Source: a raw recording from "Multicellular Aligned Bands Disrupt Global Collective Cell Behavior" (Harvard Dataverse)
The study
The authors confine primary pig aortic valve interstitial cells to microcontact-printed circular collagen islands on soft (~20 kPa) polyacrylamide gels and study how the cells behave collectively. Separate experiments image untreated islands daily or deplete calcium with EDTA.

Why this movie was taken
It is one of a set of 24 h time-lapses following single untreated islands, not chosen for what it shows. The cell type is inferred from the paper. Grey is phase contrast; red is the authors' overlay, inferred to be propidium iodide (dead-cell nuclei), reportedly applied at the start. Red is uncalibrated and changes across the whole experiment, so fading does not show recovery or clearance. There are 50 frames, inferred to be 30 min apart (about 24.5 h), with no printed clock or scale; the island is nominally 400 µm across, about 1 µm per pixel. Culture age at the start is unknown; no stimulus is recorded. The crop follows the island, so whole-island drift may be hidden; any black margins lie outside the camera field. Grey was normalised to each frame's median; abrupt whole-frame focus or shading changes are artefacts.

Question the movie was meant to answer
How do the shape, orientation, movement and survival of cells confined to a circular island change, if at all, over about a day, and where on the island?

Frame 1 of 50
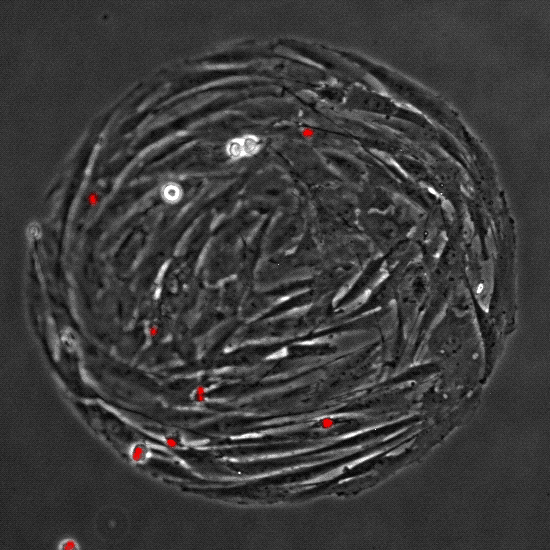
Valve interstitial cells, the fibroblast-like cells that maintain aortic leaflet matrix, have filled a collagen disc on a soft gel and now form a crowded, contractile sheet. They grip collagen through integrins and pull with actomyosin, passing tension to neighbours through cell-cell junctions. Beyond the printed edge there is little to adhere to, so cells at the rim can spread only along it or inward. In other confined spindle-cell cultures, this edge guidance plus crowding aligns cells along the boundary, and a disc then has to hold orientation defects inside it, typically two off-centre ones (PMC8767198). The movie asks whether that order, and the cells' survival, holds over a day without treatment.

The pattern is already established: long, thin cells curve along the upper-left and lower rim, whereas the interior holds shorter bundles at conflicting angles that turn or meet sharply at the lower left, above the centre and in the right interior. Toward the right, some cells are broader and flatter, so alignment is uneven.

Most cells exclude the presumed propidium iodide. About seven stained nuclei, mostly in the left and lower island, mark cells with failed membranes, one of them rounded at the lower-left edge. A rounded pair and a single round cell in the upper-left interior are unstained; they may be dividing or loosely attached, and one frame cannot tell. Movement is likewise still unknown.

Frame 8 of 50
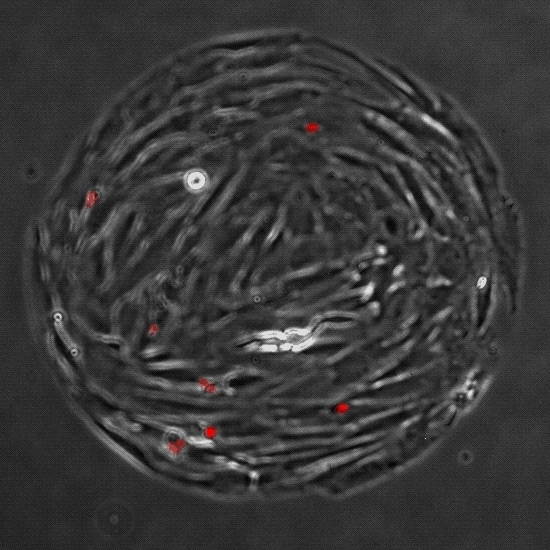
The sheet is remodelling while staying confined: cells slide past one another, and several briefly loosen, round and respread. Stained dead nuclei act as passive tracers. Two in the lower-left move roughly 30 µm rightward along the lower bundles in about 3.5 h, while those near the left and upper rim barely move. This unequal motion cannot come from the crop and suggests local streaming, probably driven by living neighbours' actomyosin, rather than rotation of the whole island.

The unstained rounded pair is gone within one frame, as expected if daughters respread, though detachment is possible. Two sites look more like division. In the lower bundles, a cell with a long process swells into a ring in frame 4, is two joined bodies in line with its bundle 30 min later, and is flat by frame 6. At the lower-right rim, a lens-shaped cell becomes two touching lobes in frame 7, then small bright pieces. Cells in the right interior also turn bright and compact, then flatten or break up; a spindle cell below the centre bulges while keeping its processes, then becomes a longer, bright double strand. None is proven. The single round cell stays round throughout, favouring loose attachment or arrest over ordinary mitosis.

The right side now looks narrower-celled and more aligned, although softer focus exaggerates this. The same seven island nuclei remain stained, with no new ones.

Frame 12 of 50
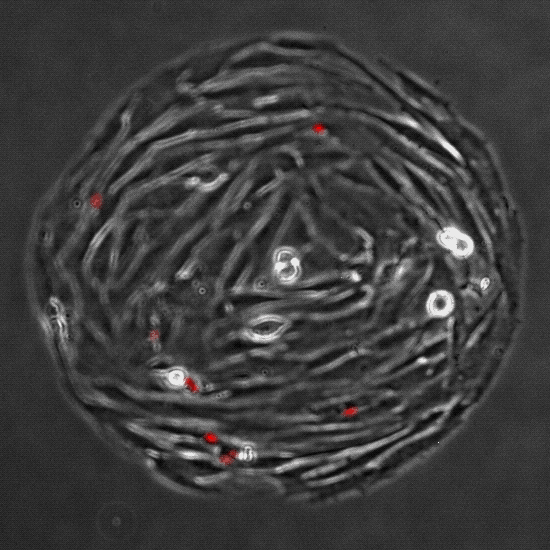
Several cells are probably dividing inside the crowded sheet. A living cell rounds for mitosis by loosening adhesions and stiffening its cortex, then daughters respread. The clearest case is near the centre, where a cell rounds and within 30 min is pinched into two lobes. In the right interior, two cells round; one becomes a cluster and the other a paired body, before elongated cells occupy the site. A left-rim cell similarly rounds and opens into paired strands, so probable division is not confined to one zone.

The long-rounded upper-left cell finally becomes an elongated, two-part body, which weakens my earlier preference for loose attachment or arrest; delayed mitosis or late respreading now fits better.

Neighbouring dead nuclei move differently: one near the lower rim travels about 40 µm rightward in 2 h, passing another that barely moves, while a third shifts slightly left. This supports sliding between bundles rather than rotation. All seven remain, with no new stained nucleus.

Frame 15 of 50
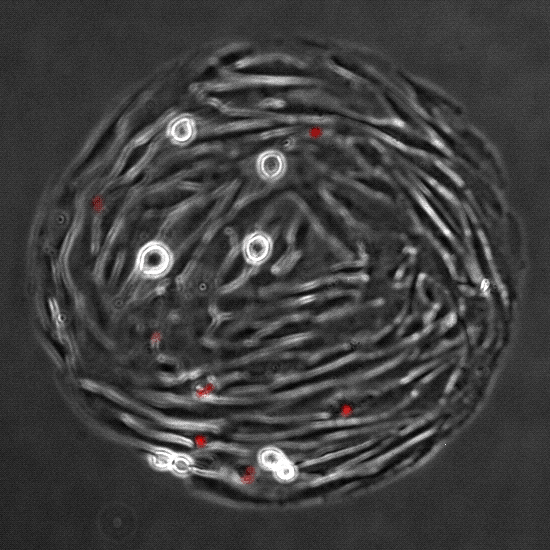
Probable divisions are now frequent in several parts of the sheet, each cell loosening, pinching and respreading within about an hour. The central pair from the last note has already flattened. Just below it, a lens-shaped cell splits into two bodies lying in line with the surrounding bundle, and both are elongated strands 30 min later. Neighbour tension or the cell's prior shape may be orienting that division. On the right, a rounded pair and a nearby ring that had just appeared also flatten by frame 14.

The rim takes part too: at the lower edge, a swollen oval becomes a touching pair in one frame, and a second pair appears at the lower left. Four more unstained cells have just rounded in the upper and left interior. They are probably entering mitosis, though detachment remains possible.

The seven dead nuclei persist with no additions. The outermost lower one moves about 20 µm rightward and outward, while its neighbour shifts about 10 µm left, strengthening the case for local shear. Overall alignment survives, so rounding cells rejoin the existing pattern.

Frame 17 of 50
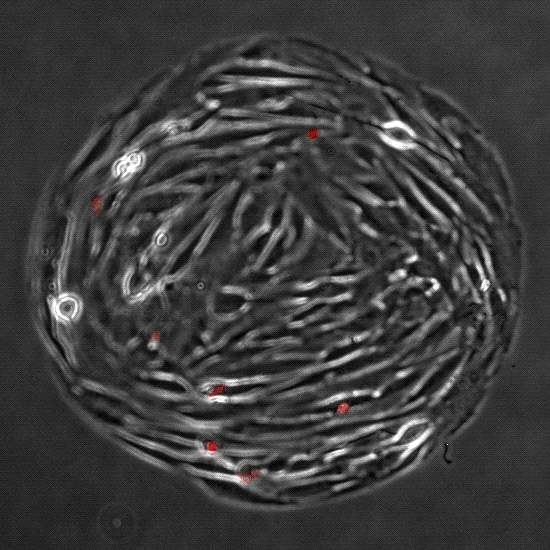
The round cells I flagged as possibly detaching were most likely dividing. All four in the upper and left interior become lobed or begin extending within 30 min, and by the next frame slender strands lie in their places. The upper-left pair separates along its bundle, again consistent with neighbour-guided division. Both lower-rim pairs also flatten, so crowding has not stopped proliferation at the edge or inside.

The sheet is also supplying the next candidates. A spindle cell near the upper-left rim swells into a lens, then becomes a lobed cluster 30 min later, while a swollen left-rim cell becomes round. Bright lens-shaped cells at the upper-right and lower-right rim may be at that early stage, as actomyosin and osmotic pressure probably round them up.

Two lower-left dead nuclei move about 10 µm rightward, taking the island as 400 µm wide, while those at the left and top barely move. Local sliding therefore continues. The same seven stained nuclei remain, with none added, and circumferential order survives this turnover.

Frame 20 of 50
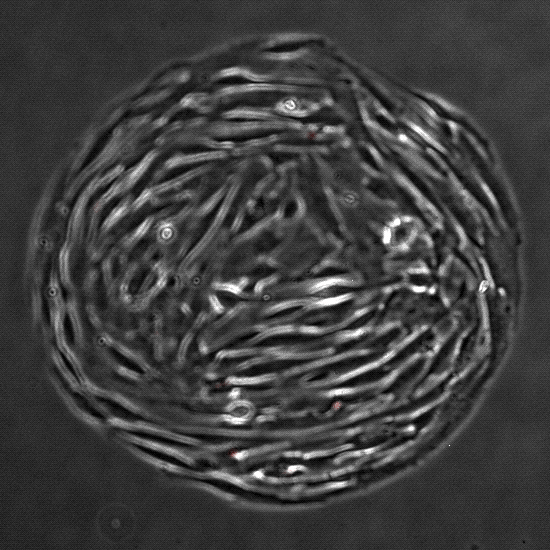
Two of the cells flagged earlier complete probable division, with daughters laid along the rim. The round left-rim cell becomes two stacked lobes within 30 min and flattens into the edge band by the next frame; the upper-right lens-shaped cell pinches, then its halves pull apart along their bundle. Guidance by cell shape and neighbour tension would explain how proliferation adds cells without breaking circumferential order. The lower-right lens shrinks and flattens without a visible pair, so its division is unproven.

A right-interior cell has now rounded into a bright-edged ring, and another swells in the lower-left interior; either could be next. The upper-right outline also becomes slightly indented, perhaps from local contraction or weaker edge attachment.

Two lower dead nuclei shift roughly 15–30 µm rightward, one farther inside drifts about 5 µm left, and the top one stays put, consistent with continuing shear. Stain has faded, hiding two left-side nuclei, so unchanged survival can no longer be read from the count.

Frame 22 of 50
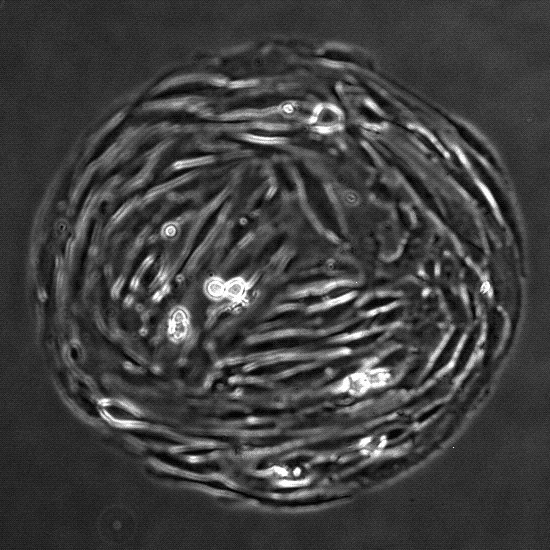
The sheet passes through another dense burst of probable divisions, comparable to the one about three hours earlier and mostly inside the island. Both cells I flagged finish: the right-interior ring becomes two bright strips, the lower-left cell pinches into lobes, and each site then holds flat or slender cells. Meanwhile several more cells round within 30 min. One just right of centre is already two-lobed when it appears and becomes aligned strands by the next frame; a left-interior cell becomes two-lobed, and one in the lower right stretches into a cluster along its bundle. This speed fits daughters quickly rebuilding integrin adhesions.

The central-left pair stays round and bright-edged, probably raised above its neighbours, and has blebs or debris beside it; late division and detachment both remain possible. A fresh ring near the top may enter mitosis next.

The rim stays circumferential and the upper-right indentation shallows, favouring a temporary pull over edge failure. No stained nuclei remain visible, so neither survival nor tracer movement can be judged.

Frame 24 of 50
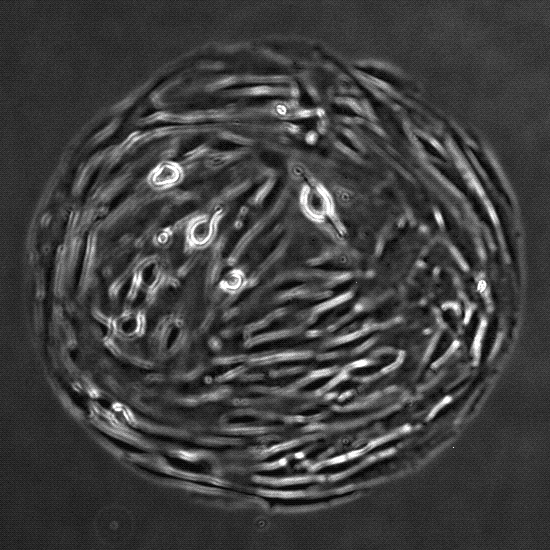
The interior is feeding another group of cells toward probable mitosis as the last ones finish. The flagged ring near the top becomes two lobes within 30 min, then loses its rounded form, leaving short strands beside a small bright body at the place of the older dead nucleus. A lens-shaped cell at the lower-left rim rounds up and, by the next frame, becomes small bright pieces among flattened strands, so its division is probable but less clear.

Three interior cells have rounded within one frame. The one just above centre was a long spindle and now swells in its middle while keeping a thin process at each end; another keeps a single tail. Mitotic cells in other cultures keep such retraction fibres, along which daughters respread into the mother's former footprint (PMC7614879).

The central-left pair behaves differently: its bodies crowd together, then only one round body with a small lobe remains. One may have respread or lifted off; this slow, uneven outcome makes ordinary division less certain. The rim and the interior's conflicting bundles persist. Without visible stain, survival remains unreadable.

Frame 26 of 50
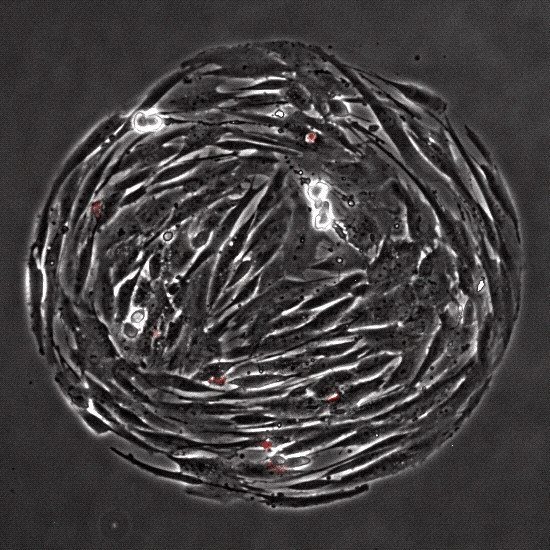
Rounded cells keep completing probable division along the axes they held beforehand. The upper-left interior cell becomes paired strands in its bundle within 30 min. The tethered cell above centre pinches into lobes strung between its two processes and is still rounded an hour later, as if those attachments guide its daughters. A lower-left interior ring becomes two bodies, and a cell newly rounded at the upper-left rim becomes two-lobed, with a thin process running along the rim. The tailed cell shrinks and flattens without a clear pair, so its division is unproven. The central-left body opens into a lens and then blends into the spindles, favouring respreading over loss.

Seven stained nuclei reappear at or near the places of the earlier seven, as the focus sharpens abruptly. Equally soft frames earlier in the day still showed them, and neighbouring islands lose and regain stain at the same times, so the gap is an acquisition change rather than clearance of dead cells. There is no sign of a net rise in death during the burst, although the two lowest nuclei had moved too far to match with certainty.

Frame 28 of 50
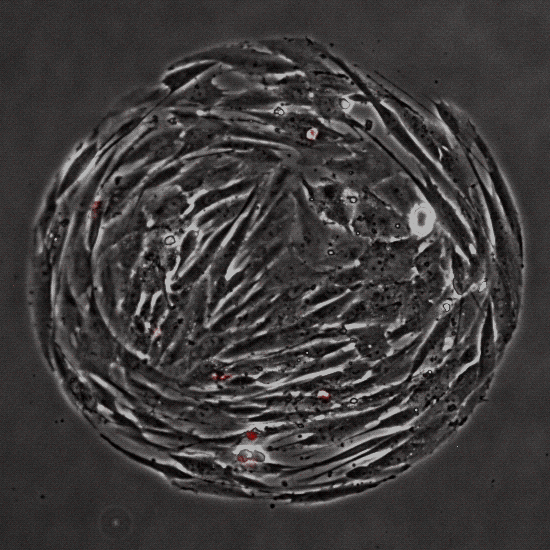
The latest dividing cells have re-adhered, and fewer replace them, so the burst appears to be easing. By frame 27 the upper-left rim pair, lower-left interior pair and tethered cell above centre have all lost their rounded form. The tethered cell's probable daughters lie flat along its former axis, then become broad patches rather than spindles, perhaps because tension is less aligned there. A lens-shaped cell in the lower interior swells and flattens within the hour without a visible pair, so its division is unproven. A rounded body near the top shrinks, while a right-interior cell has just rounded and is probably entering mitosis.

The local flow has reversed: taking the island as 400 µm wide, the two lowest dead nuclei move about 12 and 25 µm left, whereas earlier tracers there mostly moved right. Left and top nuclei barely move. This suggests shifting pulls between neighbours, not a fixed circulation. Seven stained nuclei remain, with no evident addition.

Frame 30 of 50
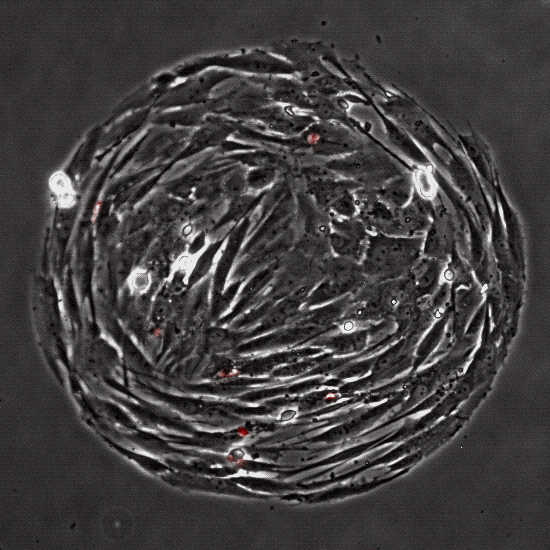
Division has not wound down as I suggested: a fresh cluster of cells is rounding, now including the left rim. At the upper-left rim, a spindle becomes a touching pair within 30 min and is flat strands by frame 30, with its lobes lying along the edge. A second left-rim cell rounds in frame 29 and is two-lobed, again roughly along the edge, in frame 30. Attachment to neighbours and the printed boundary probably orients these axes.

Inside on the left, a swollen lens becomes a bright, irregular body along its bundle while another cell rounds nearby; neither division is proven. The right-interior ring flattens into curved strands within 30 min. A bright oval then appears just above it, probably a new cell, though re-rounding is possible. Nearby, flat cells show sharper, angular margins.

The two lowest dead nuclei drift another 7–10 µm left, whereas two farther inside move about 5 µm right, strengthening the case for shear between bundles. All seven persist, with none evidently added.

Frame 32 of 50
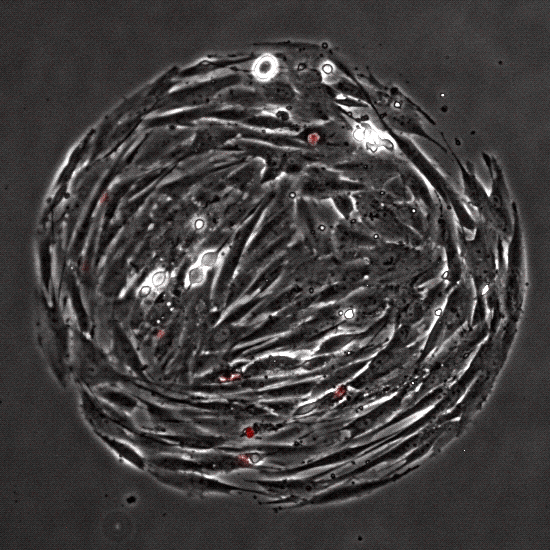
Two flagged left-interior cells strengthen the case for division: the round one becomes two-lobed within 30 min and its halves draw out along their bundle, while the irregular neighbour opens, then becomes two joined bodies. The left-rim pair flattens into the edge. At the top rim, a spindle swells and becomes a ring with thin processes still running along the edge, probably entering mitosis.

The right-interior oval departs from this pattern. If it is the same cell, its body shifts roughly 40 µm toward the top, along a thin strand, in 30 min, then becomes an unstained, blebby cluster. Recoil along a tether, perhaps during a disturbed division or early death, would explain this. Nearby, the upper-right rim opens into a notch with free spindle tips, suggesting contraction is outpulling edge attachment; whether the two are linked is unclear.

Three lower dead nuclei now drift 5–8 µm right, reversing again. A faint eighth stained spot appears farther down the left rim. The left dead nucleus had been drawing out into a tail along the rim and is smaller once the spot appears, so this is most likely a sheared-off fragment rather than a new death.

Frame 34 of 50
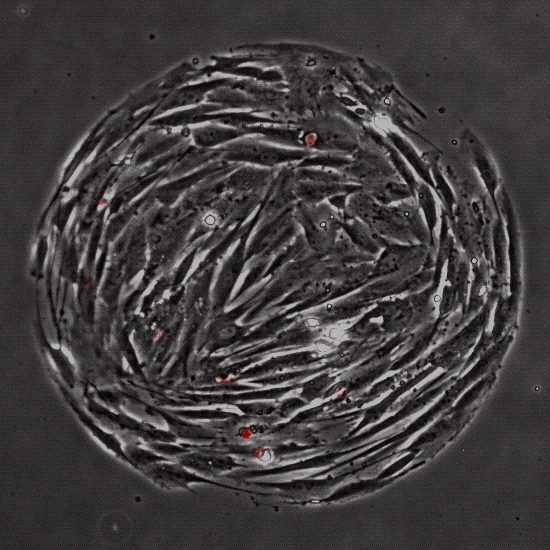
Dividing cells keep rejoining the sheet as it patches its own gaps. The two-lobed left-interior cell becomes slender strands along its bundle within 30 min, and its neighbour ends as small bright pieces and strands, a less clear division. The top-rim ring collapses to a crescent, then flat spindles along the edge, with no clear pair. Right of the lower centre, a cell rounds with a long process still attached, then becomes lobed by frame 34, probably dividing.

The upper-right blebby cluster condenses into one bright body tapering along its bundle. It is still unstained, which weakens early death and makes respreading plausible. Spindles extend across an angular opening above centre. The rim notch first widens, its spindle tips pulled free of each other, and then begins to narrow by frame 34 as an edge cell reaches back into it, so spreading is probably starting to counter contraction.

The outermost lower dead nucleus moves about 13 µm rightward while two farther inside slip at most 3 µm left. The left-rim fragment moves about 10 µm farther down the rim.

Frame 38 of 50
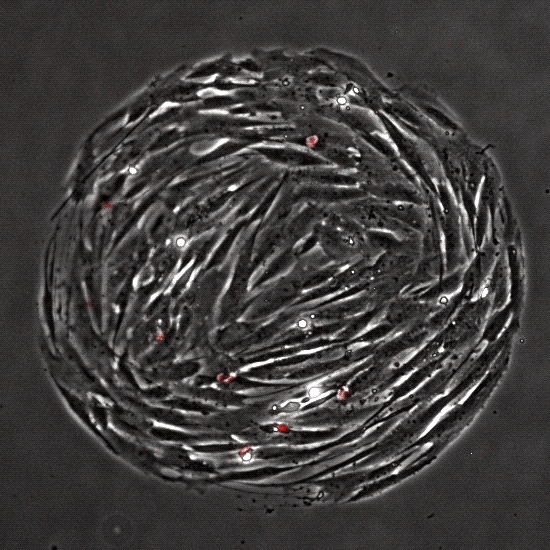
The sheet is losing its central mismatch as it closes its gaps by spreading and sliding, with few obvious roundings. Above the centre, broad and angular cells had filled a wedge between bundles of different direction. As those cells become narrower and line up with the diagonal bundles below them, two opposite orientation defects there cancel between frames 36 and 37, leaving one sharp turn in the right interior and one at the lower left. Models of spindle cells in a disc relax in this way, ending with two defects (PMC8767198).

At the upper-right rim, spindles now bridge the notch into a nearly continuous edge, so contraction did not permanently outpull adhesion. The bright body beside it disperses into flatter strands, favouring respreading. One lower-interior spindle goes from a swollen ring to two bodies along its bundle within 30 min, a probable division. The lobed cell right of the lower centre flattens beside a small round body; another such body in the upper-left interior rides about 30 µm down-left. Both stay round and unstained too long for ordinary mitosis and are probably remnants or loosely attached cells.

Local shear strengthens: the two lowest dead nuclei pass each other, the inner moving about 30 µm right, the outer 13 µm left. The left-rim fragment slides about 18 µm farther down. No new stained nucleus is evident.

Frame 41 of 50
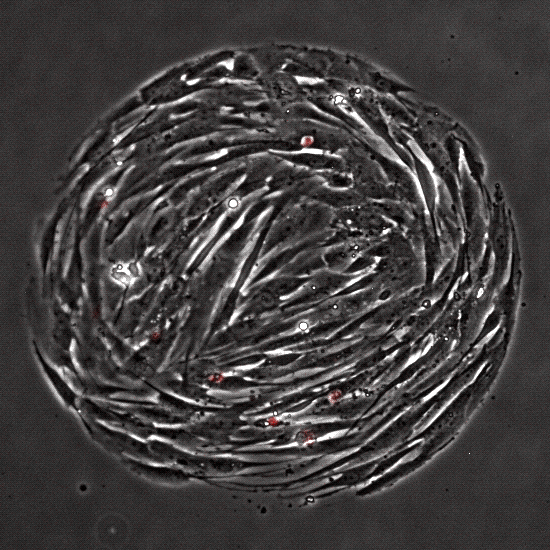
The living sheet is sliding in opposite directions within adjacent bundles. The outermost lower dead nucleus moves about 55 µm rightward in 1.5 h, steadily across all three intervals, while its inner neighbours slip only about 3–5 µm left. It had drifted the other way before, so the local pull has reversed again. Two unstained round bodies in the upper-left also diverge: one travels about 55 µm toward the centre along its bundle, the other about 25 µm down-left. Neighbouring cells probably crawl past each other and carry these weakly attached bodies.

Below the centre, slender spindles extend down-left until they meet the lower bundles obliquely. Interior bundles keep to a shared diagonal, although they still bend abruptly above the centre.

The paired lower-interior body flattens within 30 min, supporting division. A left-interior cell swells in frame 40, then becomes a blebby, unstained cluster; division and early death both remain possible. All seven dead nuclei and the left-rim fragment persist, with no evident addition.

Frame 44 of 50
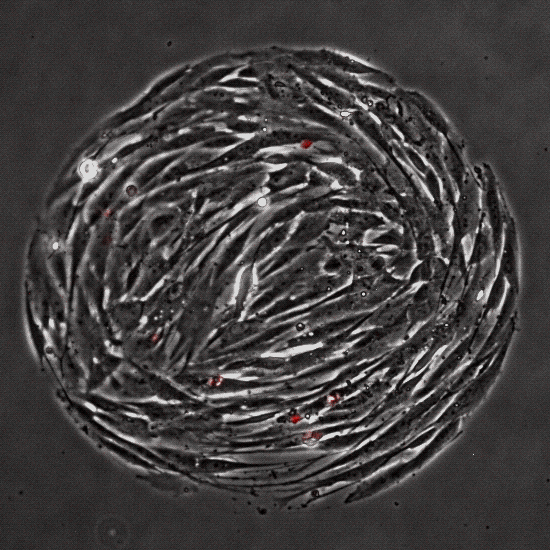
Division resumes after the quieter stretch, and its axis again follows tissue alignment. An upper-right spindle rounds into a ring, becomes two bodies in line with its bundle 30 min later, then loses its rounded form among flat strands. The left-interior blebby cluster shrinks and spreads without staining, making respreading more likely than death. A lower-left rim cell rounds and flattens within 30 min without a clear pair. An upper-left rim cell has just rounded, while the long spindle near the centre shortens and thickens, perhaps preparing to divide.

In the right interior, broad cells develop angular margins and pointed protrusions, probably by retracting and re-extending against neighbours.

Sliding remains local: one lower dead nucleus moves about 18 µm rightward, while the outermost goes right and largely returns. The left-rim fragment, if the same, reverses and travels about 60 µm up the left side. Two round remnants turn from bright to dark within 30 min. The upper-left one takes up weak but distinct stain at that moment, as expected when a membrane fails, whereas the lower-centre one stays unstained; a third stays bright. This is probably the late death of a loosely attached body, not of a cell in the sheet.

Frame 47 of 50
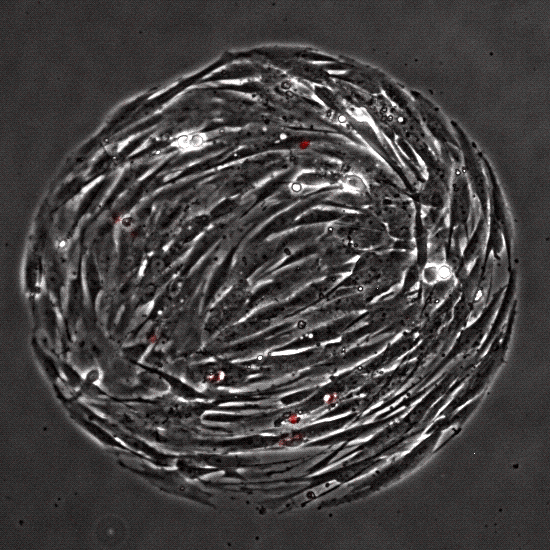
Two fresh probable divisions follow the usual fast course, but their axes differ. One upper-left interior cell rounds by frame 46 and 30 min later is two lobes along its bundle. A right-side cell rounds in the same frame and becomes a touching pair lying roughly across the steep spindle beside it. It divides close to the sharp turn in the right interior, where conflicting tension may weaken the guidance I described. The upper-left rim cell flattens without a clear pair, and the central spindle blends into its neighbours without rounding, so my suggestion of its division is unsupported. As it does so, the abrupt bend above the centre smooths into an arc, and the interior bundles become more parallel. An upper-interior cell compacts and a tailed lower-left rim cell rounds, both unstained.

The notched right rim smooths again, probably by cell re-spreading. The outermost lower dead nucleus stays put, then jumps about 17 µm left in the last interval, while its neighbours barely move. The upper-left remnant stays weakly stained and slides about 25 µm down to meet two older stained fragments. No spread cell in the island gains stain.

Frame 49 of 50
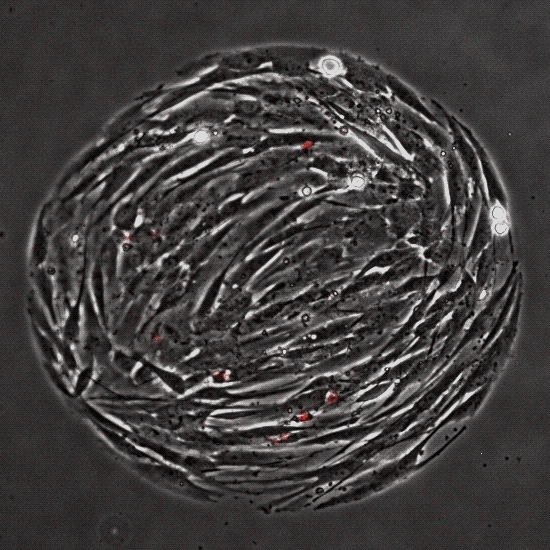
Division is still under way at the end of the day, and the rim again steers it: a right-rim cell rounds by frame 48 and 30 min later is two touching bodies stacked along the edge. A top-rim cell swells, then rounds, probably entering mitosis. The right-side pair has flattened by frame 48, supporting division; its steep neighbour loses its continuous outline, probably by sliding or retracting.

Other cells fit less neatly. The upper-left pair leaves one bright round body through frame 49, so perhaps one daughter respread while its sister lags. The upper-interior cell rounds and then shrinks into a lobed body, whereas the tailed lower-left cell flattens without a visible pair.

Shear continues: the outermost lower dead nucleus shifts about 10 µm left and its neighbour about 6 µm right, while the faint left-side fragments move roughly 17 µm, one inward and one downward. A small round remnant near the top darkens and gains faint stain by frame 49, so its membrane may be failing; one faint frame is weak evidence.

